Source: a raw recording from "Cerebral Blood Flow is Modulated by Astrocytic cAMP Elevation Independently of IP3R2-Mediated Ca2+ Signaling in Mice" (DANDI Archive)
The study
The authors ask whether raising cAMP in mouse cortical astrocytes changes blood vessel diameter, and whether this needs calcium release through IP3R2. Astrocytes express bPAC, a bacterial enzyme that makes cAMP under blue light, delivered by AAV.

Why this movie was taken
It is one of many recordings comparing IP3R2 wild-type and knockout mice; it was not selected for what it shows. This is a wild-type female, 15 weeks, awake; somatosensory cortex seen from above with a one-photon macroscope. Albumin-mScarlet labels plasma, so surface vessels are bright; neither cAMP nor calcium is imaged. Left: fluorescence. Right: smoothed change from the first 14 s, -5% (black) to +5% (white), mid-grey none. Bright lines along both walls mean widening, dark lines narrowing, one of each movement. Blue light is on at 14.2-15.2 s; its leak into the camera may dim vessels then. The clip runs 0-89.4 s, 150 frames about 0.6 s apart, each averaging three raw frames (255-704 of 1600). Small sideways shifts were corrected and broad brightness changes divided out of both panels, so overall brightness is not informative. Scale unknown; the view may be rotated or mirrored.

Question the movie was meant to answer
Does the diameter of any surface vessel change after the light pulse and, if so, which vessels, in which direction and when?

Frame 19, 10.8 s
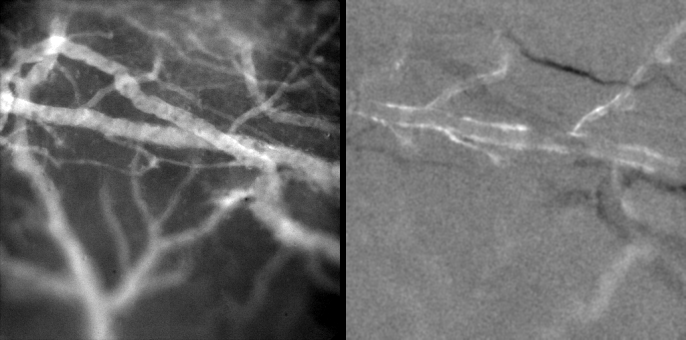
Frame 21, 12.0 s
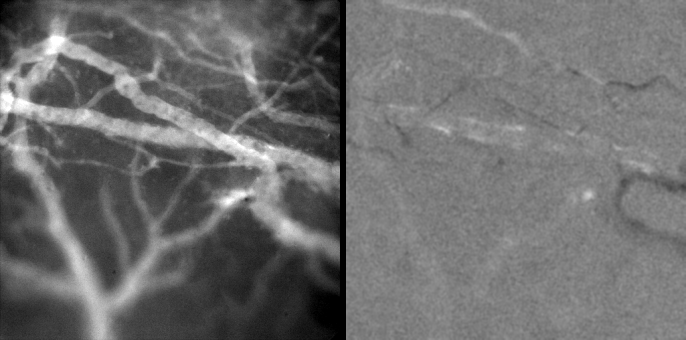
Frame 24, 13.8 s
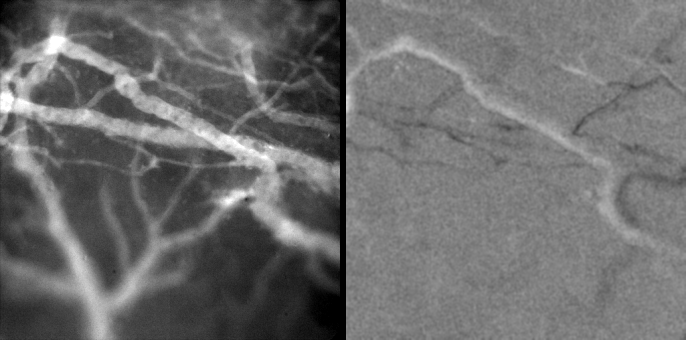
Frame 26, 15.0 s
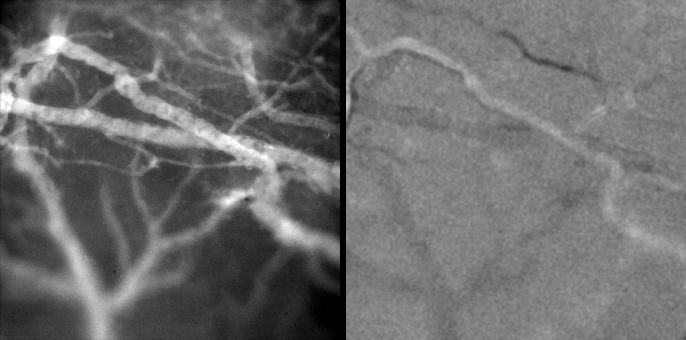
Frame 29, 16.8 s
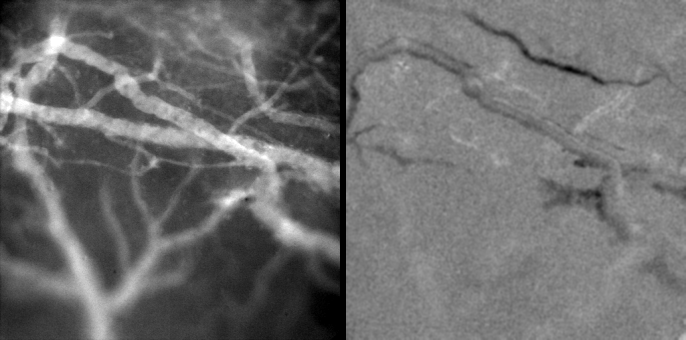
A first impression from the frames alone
The vein's plasma-rich filling follows the end of each arterial dilation, not its start. Whole-lumen brightening of the diagonal trunk follows the larger arterial dilations. The artery peaks near 11 s, has mostly narrowed by 12.6 s, and the vein is bright at 13.8 s. It peaks at 59 s, is near rest by 61.2 s, and the vein is bright at 61.8 s. It is wide at 71-73 s, falls by 73.8 s, and the vein is strongly bright by 76 s. It is wide from 83.4 to 86.4 s, fading at 88.8 s, and the vein is bright at 89.4 s. Lag from dilation onset stretches with dilation length, and during the long final dilation the vein does not brighten, whereas lag from re-narrowing stays at roughly 1-2 s. This refines the notes' '2-4 s after a dilation'. Plasma excludes red cells, so the inference is that venous red-cell fraction falls as inflow drops, rather than when the surge arrives.

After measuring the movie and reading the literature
One vein dims during, brightens after, artery widening
In one recording of one awake mouse, a surface vessel that looks like a vein brightened after 11 of 12 artery widenings had ended and during none of them, but whether the end of widening sets the timing is not settled, five other recordings did not clearly repeat it, and the cause was not tested.

Arteries in awake cortex widen spontaneously. Here a nearby trunk that looks like a vein changes brightness around each widening. The reader proposed that it brightens when the widening ends, because the red-cell fraction falls as inflow drops. The missing test, run now, does not settle the timing: end is the tighter clock, but against time-shifted controls p ranges from 0.02 to 0.19 with analysis choices. The proposed cause was not testable, since neither red cells nor oxygen were imaged.

What is seen is a two-phase response in one trunk, one movie, one mouse. It was brighter during 0 of 12 dilations and rose after 11 of 12. Correlation with artery width is -0.56 at zero lag and +0.55 at 3.0-3.6 s, beyond all shifted controls. The rise is greatest in mid-lumen.

For end timing: SD 0.74 s from end against 1.04 s from onset over ten peaks, onset lag growing with duration, and all ten leave-one-out sets agreeing. Against: only 6 of 10 peaks fall 1-2 s after the end; six short events by hand-windowed half-rise favour onset (0.30 against 0.57 s), and every model misses the amplitude of the single long dilation; the curve gave no end rule; the small upper vessel leans to onset.

None of five other movies clearly repeats it. In 16130419 the sign reverses with background subtraction (up during 2 or 11 of 11 dilations), so it neither supports nor refutes.

Could processing produce it? Display smoothing and contrast: unlikely, both panels agree (r=0.9999). Three-frame averaging cannot create lags of seconds, and keeping every second frame leaves the same correlations, but 0.6 s steps are close to the differences in SD being compared. Division by broad brightness could add zero-lag dimming as arteries widen, and backgrounds do dim in all five other movies; the main result survives local background subtraction. Excerpting matters: the clip ends during the last brightening, so that peak time is a lower bound, and only one long dilation is included. Motion was already corrected; brightness correlates with sharpness (0.44), so movement or focus may contribute.

The nearest paper opened, PMC11931294, reports early haemoglobin loss and later excess in large draining veins during locomotion. What remains new is the plasma-label counterpart in this trunk and the unresolved end-timing question. The source paper could not be found. Judgement: real two-phase signal, suggestive timing, unknown mechanism.

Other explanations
1. Reader's account, red-cell fraction falling as inflow drops (about 0.2). For: end is the tighter clock in 10 of 10 leave-one-out sets; narrowing rate predicts the long event with r 0.71. Against: direct test p=0.02-0.19; hand-windowed short events favour onset (0.30 against 0.57 s); no clear repeat. Red cells were not measured.
2. Venous oxygenation after the flow surge (about 0.2). Inference from haemoglobin absorption near 560 nm. Against a simple version: no brightening above the pre-dilation level at 84-88 s. Oxygen was not measured.
3. Body movement, intracranial pressure, compression or focus (about 0.2). For: trunk brightness correlates with sharpness, r 0.44, and sharpness drops at 9.6, 16.8, 72 and 84 s near dimmings; early venous haemoglobin loss in locomotion is published (PMC11931294). Against: shifts at most 0.1 px (but already motion-corrected); the curve peaks 0.3-1.4 s later, although along most of the trunk the delay is only about 0.2 s, so advection is suggested, not shown.
4. Normalisation or light leak (about 0.05): see the full report.

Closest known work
Nearest: PMC11931294 (opened, passages). Same: two-phase venous response with early loss and later excess, in awake mice around spontaneous events. Differs: total haemoglobin by spectroscopy, large midline draining veins, locomotion onset as clock. Left as new: plasma-label brightness in one trunk, up after 11 of 12 dilations and during 0 of 12, with unresolved onset/end timing. PMC10487464 (opened): same label, arterioles only in passages read. PMC8270975 (opened): arteriole and capillary timing; no venous plasma brightness in passages read. PMC6893036 (opened, one passage): methods passage on oxygen imaging in awake mice; no test of this.

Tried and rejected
Pure fixed delay from onset: fails the one long dilation (r 0.28), one event only. Vein widening as the main cause of brightening: disfavoured. Light pulse: occurs once, events recur. Onset-windowed duration slopes (trunk 0.77, interval 0.45-1.67): not relied on, the search window depends on offset. Small upper vessel: leans to onset (SD 1.20 against 1.53 s; the reverse, 1.03 against 0.84, without the longest event). Upper-left vein of 16130401: flashes but is not locked to the artery (max r 0.12 against shuffle 0.18). My earlier statement that veins in three other mice brighten during dilation is withdrawn: their r at 0.6 s (0.66-0.70) used background subtraction, and a check shows the sign depends on it in 16130419, while 16130398 is near chance (14 of 26).

